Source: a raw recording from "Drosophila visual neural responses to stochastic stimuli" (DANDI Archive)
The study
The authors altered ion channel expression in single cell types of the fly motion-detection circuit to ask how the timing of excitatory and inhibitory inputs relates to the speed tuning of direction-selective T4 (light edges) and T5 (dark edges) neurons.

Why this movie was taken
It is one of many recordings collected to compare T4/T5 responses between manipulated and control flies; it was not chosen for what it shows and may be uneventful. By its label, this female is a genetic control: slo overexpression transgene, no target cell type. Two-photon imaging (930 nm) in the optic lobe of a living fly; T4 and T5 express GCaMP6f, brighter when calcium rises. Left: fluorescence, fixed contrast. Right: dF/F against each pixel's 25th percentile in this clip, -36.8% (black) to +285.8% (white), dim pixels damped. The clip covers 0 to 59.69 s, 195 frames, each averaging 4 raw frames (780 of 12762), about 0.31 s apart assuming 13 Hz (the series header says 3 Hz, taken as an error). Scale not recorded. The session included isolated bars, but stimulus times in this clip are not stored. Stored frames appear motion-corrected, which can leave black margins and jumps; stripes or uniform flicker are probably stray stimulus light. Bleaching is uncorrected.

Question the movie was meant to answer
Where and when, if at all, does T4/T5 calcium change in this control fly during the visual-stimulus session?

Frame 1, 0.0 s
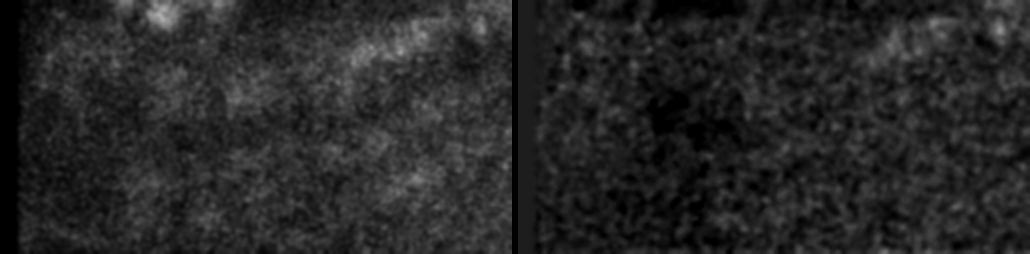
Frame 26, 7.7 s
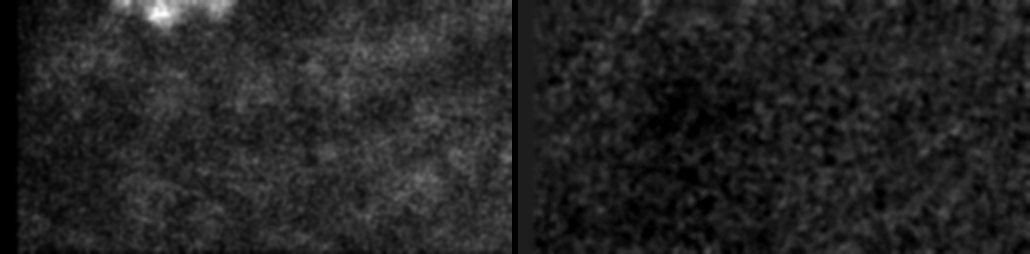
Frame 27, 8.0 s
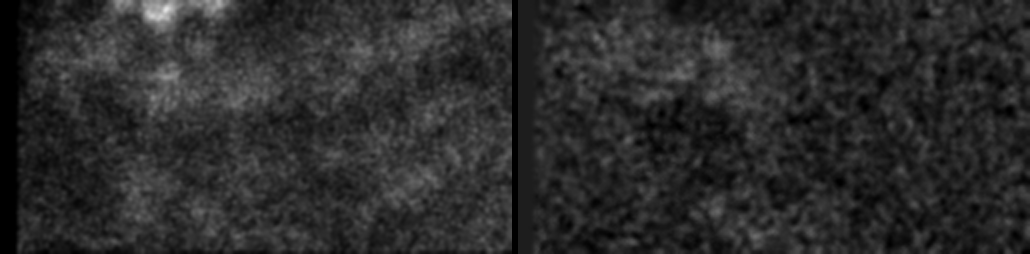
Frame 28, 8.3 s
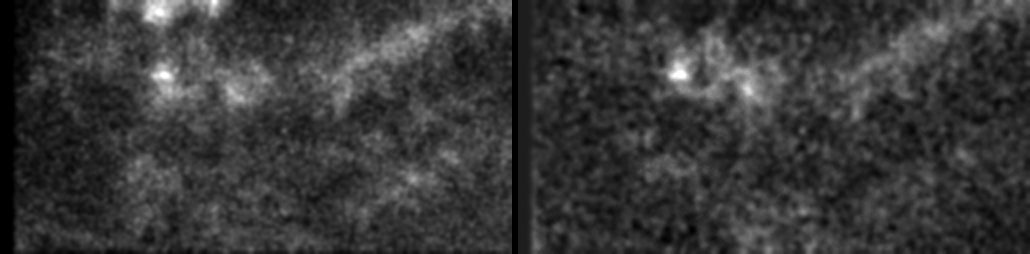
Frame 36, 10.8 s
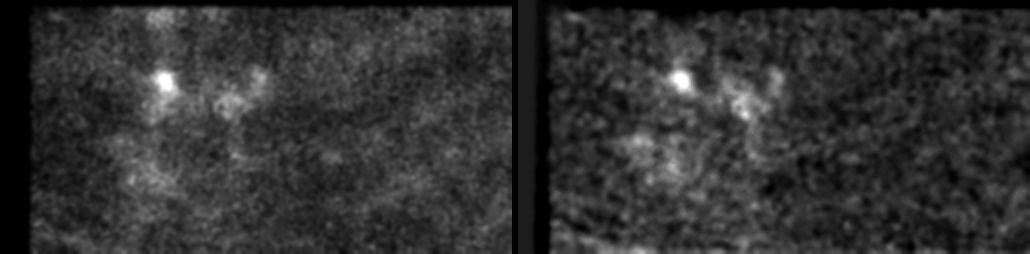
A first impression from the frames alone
Responses fit a cycle of about 24 s, each with an onset, a first wave and a second wave about 12 s later. Seen: onsets come near 8.0, 32.0 and 56.6 s. First waves peak near 12.3 and 35 s, and second waves near 24.6 and 47 s. The diffuse plateau begins around each onset and falls after each second wave. The wait from onset to first wave is about 4.3 s in the first cycle and 3 s in the second. Both first and second waves come about 1.3 to 1.6 s sooner in the reversed cycle. Inference: an edge crosses, leaves the screen changed, and an edge of opposite polarity later restores it from the same side. Starting from the other side would move both waves by a similar amount if the recorded receptive fields are off centre. If so, the first and second waves of a pair could be mainly T4 and mainly T5, or the reverse, which would explain why they run through different processes. Only two full cycles are present and stimulus times are not stored.

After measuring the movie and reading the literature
Paired light and dark edges, then reversed
In the first minute of all six fly recordings opened, motion-detecting neurons respond in four waves on nearly the same timetable, which is best explained by a bright edge and then a dark edge crossing the screen, followed by the same pair from the other side, although the stimulus record itself was not available.

What could not be tested comes first. No stimulus record, photodiode, ON/OFF map or later part of the recording was available, so a lasting 24 s period, the stimulus itself and the identity of the responding cells are inferred. The source paper could not be opened.

T4 and T5 neurons signal the direction of moving light and dark edges. In this control fly, calcium rises in four waves, at 12.3, 24.3, 35.1 and 46.8 s. The second follows the first by 12.0 s and the fourth follows the third by 12.2 s. The order in which places respond is kept within each pair (rho 0.84 and 0.83) and reversed between pairs (-0.80 and -0.80); quiet stretches give almost no detections.

All five other movies share the timetable, making 6 of 6. The order is less uniform. Each of the four order tests succeeds in 5 of 6 movies and all four succeed together in 4 of 6. In other4 one same-side test is absent and one reversal goes the wrong way; in other5 one reversal and one same-side test are absent. One movie, other3, also has a different sum of waits, 8.9 s rather than about 7 s. A shared stimulus program is therefore well supported, and paired edges that reverse direction are its likeliest form.

Polarity is an inference from background light. It rises across the first wave of each pair and falls across the second in 6 of 6 movies, and roughly doubles in signal-poor boxes in the 3 of 3 movies tested. In the main movie the gain is unrelated to tissue brightness. This looks like stray screen light, so the first edge was probably light. Two movies depart from a flat offset, and the main plateau has local calcium parts. The reader's 'falls after the second wave' is wrong: the fall starts before it.

The T4/T5 assignment remains unproved. Response maps are most alike for waves sharing a direction (mean rho about 0.33), less for those sharing a polarity (0.21) and least for neither (0.07); in the main fly the two second waves even disagree (-0.15). A rise at 29-31 s is unexplained.

Smoothing, frame averaging and display scaling cannot create reversing waves, but a one-minute excerpt can make a list of stimuli look periodic.

Light and dark edges are a routine way to sort T4 from T5 regions: PMC10522332 is the nearest paper opened, with PMC8769539 and PMC13211874. The finding recovers a standard probe; no new biology is left.

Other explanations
Fly-generated rhythm: below 1%; six animals share the timetable. 
Stimulus that leaves the screen unchanged between waves (thin bars, gratings): about 4%; the background steps and stays in 6 of 6. 
A very wide bright bar: cannot be told apart from a light edge then a dark edge; it is the same stimulus at each point. 
Dark edge first, with the plateau being diffuse calcium or out-of-focus neuropil light: about 10-15%; the doubling in signal-poor boxes in 3 of 3 movies tested speaks against it, but those boxes were not proved to be outside tissue, and a related paper says filters prevented leakage in its own set-up. 
Reversal is of some other stimulus property, not direction: about 5%; the mirrored order (5 of 6 for each pair of waves) and near-constant sum (5 of 6 near 7 s) favour direction. 
Processing: averaging 4 raw frames, 1 px smoothing, dF/F scaling and excerpting cannot make waves that reverse order, and the left fluorescence panel, not dF/F, was used. Averaging limits timing to about 0.3 s. Excerpting to the first minute could make a non-periodic list of stimuli look periodic: two cycles do not establish a lasting 24 s period. Motion correction may explain the failures in other4.

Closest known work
Nearest: PMC10522332 (passage opened): T4 and T5 ROIs labelled T4- or T5-dominant by response to light vs dark edges, three screens covering 270 degrees. Same: kind of probe and cells. Differs: says filters prevented leakage; no timing in the passage. 
PMC8769539 (passages opened): ON and OFF edges at 20 deg/s in four or eight directions to separate T4 and T5 terminals; pseudo-random order, different set-up. 
PMC13211874 (passages opened): T4/T5 recordings always start with ON and OFF edges in four directions; same placement at session start. 
PMC10673857 (passages opened): T4 and T5 also respond weakly to the other polarity, so a wave cannot be given wholly to one type. 
PMC5582866 (title and opening only): T4 ON, T5 OFF. 
Left as new: nothing biological; only the recovery of order and probable polarity for clips that lack stimulus times.

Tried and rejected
Peak timing with and without background subtraction gave the same 12 s intervals. A block-level permutation test with quiet-window controls, run on rereading, supported the order in 4 of 6 movies completely and failed in part for other4 and other5. Amplitude-map similarity did not isolate polarity. Stripe size hardly changed and does not by itself identify leakage. Background ramp timing was contaminated by neural signal, so no edge speed is claimed. Averaging the whole recording at 24 s could not be run.

